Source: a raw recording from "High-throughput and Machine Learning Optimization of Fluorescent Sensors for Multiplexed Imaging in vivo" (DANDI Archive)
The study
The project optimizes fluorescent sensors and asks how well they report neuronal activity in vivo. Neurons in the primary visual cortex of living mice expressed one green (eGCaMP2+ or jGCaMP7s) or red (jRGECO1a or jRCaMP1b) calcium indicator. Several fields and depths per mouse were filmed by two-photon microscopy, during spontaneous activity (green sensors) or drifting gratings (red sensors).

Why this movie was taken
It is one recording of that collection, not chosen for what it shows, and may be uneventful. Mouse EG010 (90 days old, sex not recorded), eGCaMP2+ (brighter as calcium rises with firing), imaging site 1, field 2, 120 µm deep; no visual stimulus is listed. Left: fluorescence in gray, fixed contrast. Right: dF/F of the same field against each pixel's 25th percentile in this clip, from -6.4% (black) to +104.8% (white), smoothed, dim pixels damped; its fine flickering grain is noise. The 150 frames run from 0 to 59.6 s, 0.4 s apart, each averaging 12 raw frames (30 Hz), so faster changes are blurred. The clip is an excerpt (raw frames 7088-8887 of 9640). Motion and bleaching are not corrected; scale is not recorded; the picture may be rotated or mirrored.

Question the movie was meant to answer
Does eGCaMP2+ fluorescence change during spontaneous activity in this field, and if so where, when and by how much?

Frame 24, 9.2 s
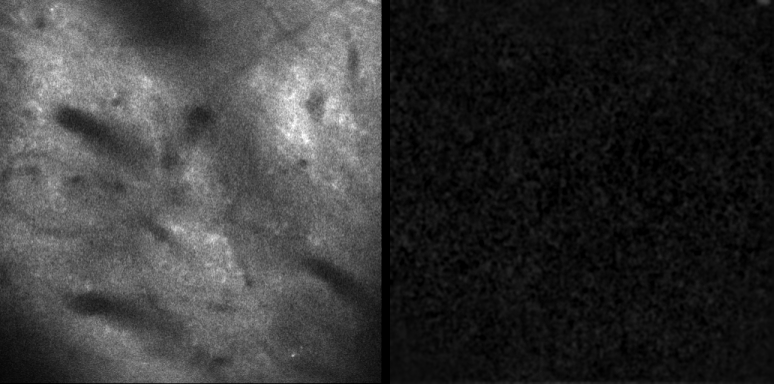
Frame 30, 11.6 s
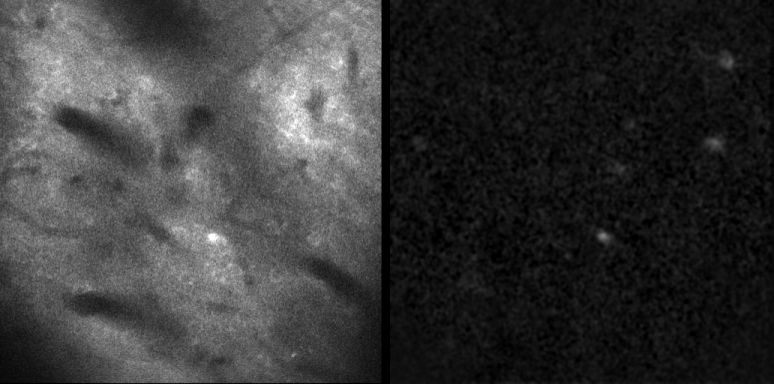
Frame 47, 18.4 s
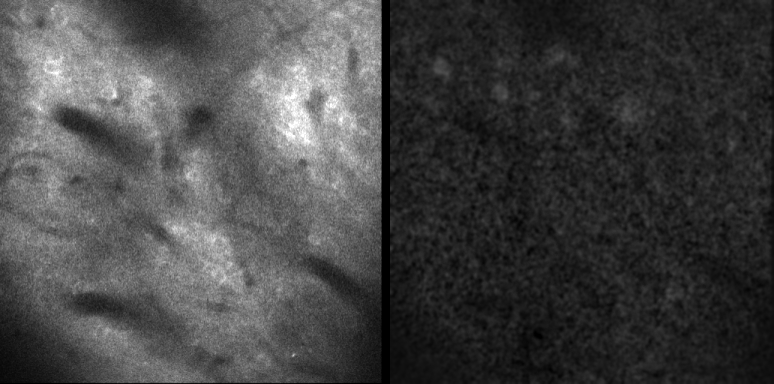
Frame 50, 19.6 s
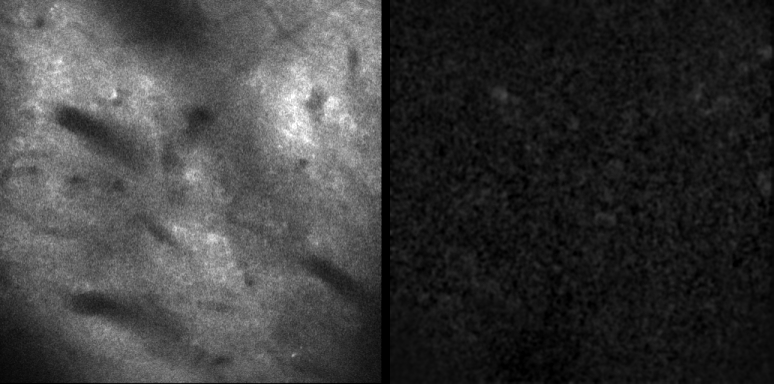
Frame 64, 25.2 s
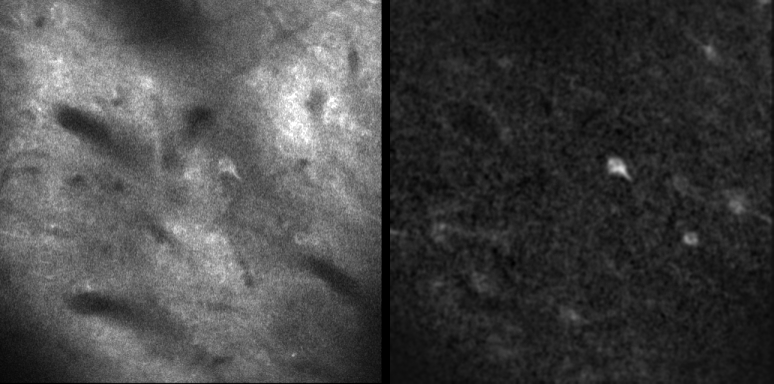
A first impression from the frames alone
One neuron fires at nearly regular intervals of about 7 to 8 s across both bouts and silence. The notes place this soma's clear transients at 6.8, 14.0, 21.6 (again at 22.8), 30.0, 35.2, 38.4, 43.2, 50.8 and 58.8 s, and the sheets show the same body at the same place at 6.8, 22.0, 30.4, 35.2, 38.8, 50.8 and 59.6 s. Several intervals are close to 7.2-8.0 s, and a grid of about 7.4 s fits most events within 1 s. The exception is one slot flanked by two events (35.2 and 38.4 s). The firing keeps this spacing whether neuropil is flat (6.8, 21.6 s) or raised (30.0, 38.4, 50.8 s), so field-wide bouts do not simply set it. Inference: an intrinsic slow rhythm, a slow input specific to this cell, or coupling to slow vascular or arousal oscillations near 0.1 Hz, which are known in cortex. The neighbouring vessel makes a vascular link worth testing. The pattern was picked out after the fact from about ten events, so chance is a real alternative.

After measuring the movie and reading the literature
Apparent eight-second rhythm in one neuron, probably chance
One neuron in a mouse's visual cortex flashed eleven times in a minute, but only four of its ten gaps were seven to eight seconds long, and once all the cells that could have been picked are counted its timing is not clearly more regular than chance.

Whether this neuron has a rhythm cannot be shown from one minute, and the fairest test available went against it. The full recording, which could decide, is not supplied.

What is seen: one soma, about two diameters from a dark vessel, gives eleven calcium transients between 6.8 and 58.8 s. They are cell-shaped and the weakest is nearly six times the noise. The reader's ten times are right to within a frame; a weak eleventh at 18.8 s, during the largest field-wide bout, was not listed.

Only four of ten intervals are 7.2 to 8.0 s, and the variation is large (0.45). When one blind procedure is run on all 69 active cells of six movies, this cell is first but only at p=0.037, and 2 of 69 fall below 0.05 where 3.5 are expected. Corrected over the thirteen cells in its field, p is 0.45. Removing the faint 14.0 s event gives p=0.15.

Evidence on the other side: the autocorrelation peaks at 8.0, 15.6, 23.2 and 29.2 s. A comb test gives p=0.0047, or 0.010 against shuffled intervals; corrected, 0.06 over the field and 0.25 over 62 cells. Leaving out the 18.8 s event also gives 0.06 over the field. Early events predict later phase in three of four variants, one of them circular, but 4 of 6 hits fall to 2 of 6 or 1 of 6 when other early events are included.

Causes: the vessel segment measured shows no matching oscillation, in a test that detects an injected 2% change. Field activity has a weak link to the cell (r=0.19, p=0.03), so timing is not wholly independent. Intrinsic, synaptic and arousal origins are untested. Movement of at most 0.2 px correlates slightly with the trace but is too small to create these transients. Averaging to 0.4 s did not create the pattern. The one-minute excerpt could have: it holds about eight cycles, and a longer record might dissolve them. Smoothing and dF/F scaling affect only the right panel; I measured the left.

Nearest opened paper, PMC10781645, already reports individually periodic visual cortex cells, with an example near 90 s. Only a shorter period in one cell would be new.

I judge chance in an active cell about 65% likely, private pacing about 15%, shared input about 15%. "Not real" refers to the rhythm, not the transients.

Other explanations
1. Slow modulation private to this cell (intrinsic or input): about 15%. For: the points listed against chance; 0 of 12 other cells in the field lock to 7.4 s. Against: 18.8, 22.8 and 38.4 s off the grid; nothing survives family-wise correction at 0.05. Intrinsic versus synaptic origin is untested.
2. Shared arousal or network input: about 15%. For: weak correlation with distant signal (r 0.19, p=0.03); r 0.34 and 0.26 with two of 12 other cells; some field power at 8.6 s. Against: field autocorrelation only 0.15 near 7.6-8 s; other cells share at most 3 of 11 events within 0.4 s. Pupil and locomotion could not be tested: not supplied.
3. Vessel link: about 3%. Against: vessel-width component 0.081 px at 7.4 s (null 95th percentile 0.106, p=0.18) and p=0.61 at 7.8 s; an injected 2% oscillation gave 0.42 px; width-soma r=-0.15, p=0.10. An earlier run with a misplaced soma region gave r=-0.14, p=0.07. Tested on one vessel segment about 38 px from the soma (inference from coordinates). Flow and wall calcium untested.
4. Motion, averaging or display artefact: about 2%. Shifts are at most 0.2 px. Two correlations went against me: horizontal shift with the trace r=-0.28, p=0.01 using the misplaced region, and vertical shift r=0.28, p=0.01 with the corrected trace and the lower part of the image excluded (horizontal then r=-0.12, p=0.16). Vertical shifts of 0.05 px cannot make transients up to 134% (inference). Jittering events by 0.2 s leaves p at 0.044 median, 0.11 worst, so 0.4 s averaging does not create the pattern.

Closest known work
PMC10781645 (opened), nearest: minute-scale oscillations in entorhinal cortex, also reporting that a fraction of visual cortex cells have ultraslow periodic calcium activity without population sequences. Same: mouse visual cortex, two-photon calcium, single-cell autocorrelation. Different: example visual cortex cell peaks at 0.011 Hz (about 90 s), long recordings on a wheel, possibly reflecting running speed. Left as new here if real: only the shorter period of about 7.5 s, in 1 cell.
PMC6458908 (opened): single prefrontal neurons have 1/f infraslow spiking and timescale-dependent population coupling. Same: cells weakly tied to the population. Different: electrophysiology, no periodic cell in the passages read.
PMC4908144 (not opened): rhythmic slow bursting in layer 6b neurons, per abstract; deep layer, unlike 120 um.
PMC12361817 and PMC11023696 (not opened): vasomotion in awake mouse, no single-neuron link in the abstracts.

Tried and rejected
My first region was 8 px off, between the target and a ring-shaped neighbour, because the saturated display hid the true peak; the soma traces in checks and the main_target row of a check used it. Headline numbers use the corrected mask; a disk on the correct soma in a check gives comb p=0.004 and interval-shuffle p=0.008. Raw trace without surround subtraction loses the 14.0 s event and CV becomes 0.58. Rayleigh over 3-15 s with all 11 events picks 4.0 s, p=0.03, rather than 7.4 s. A check has 6 of 62 cells below 0.05 on the comb test (3.1 expected), so that test may be liberal; two hits at the 5.0 s edge are jGCaMP7s and may reflect slow decay (inference). CV test: 6 of 69 cells below 0.05. Removed from my first version: a statement that bright neighbours do not follow, then unmeasured (now), and that extra events abolish the hold-out result in every measure.

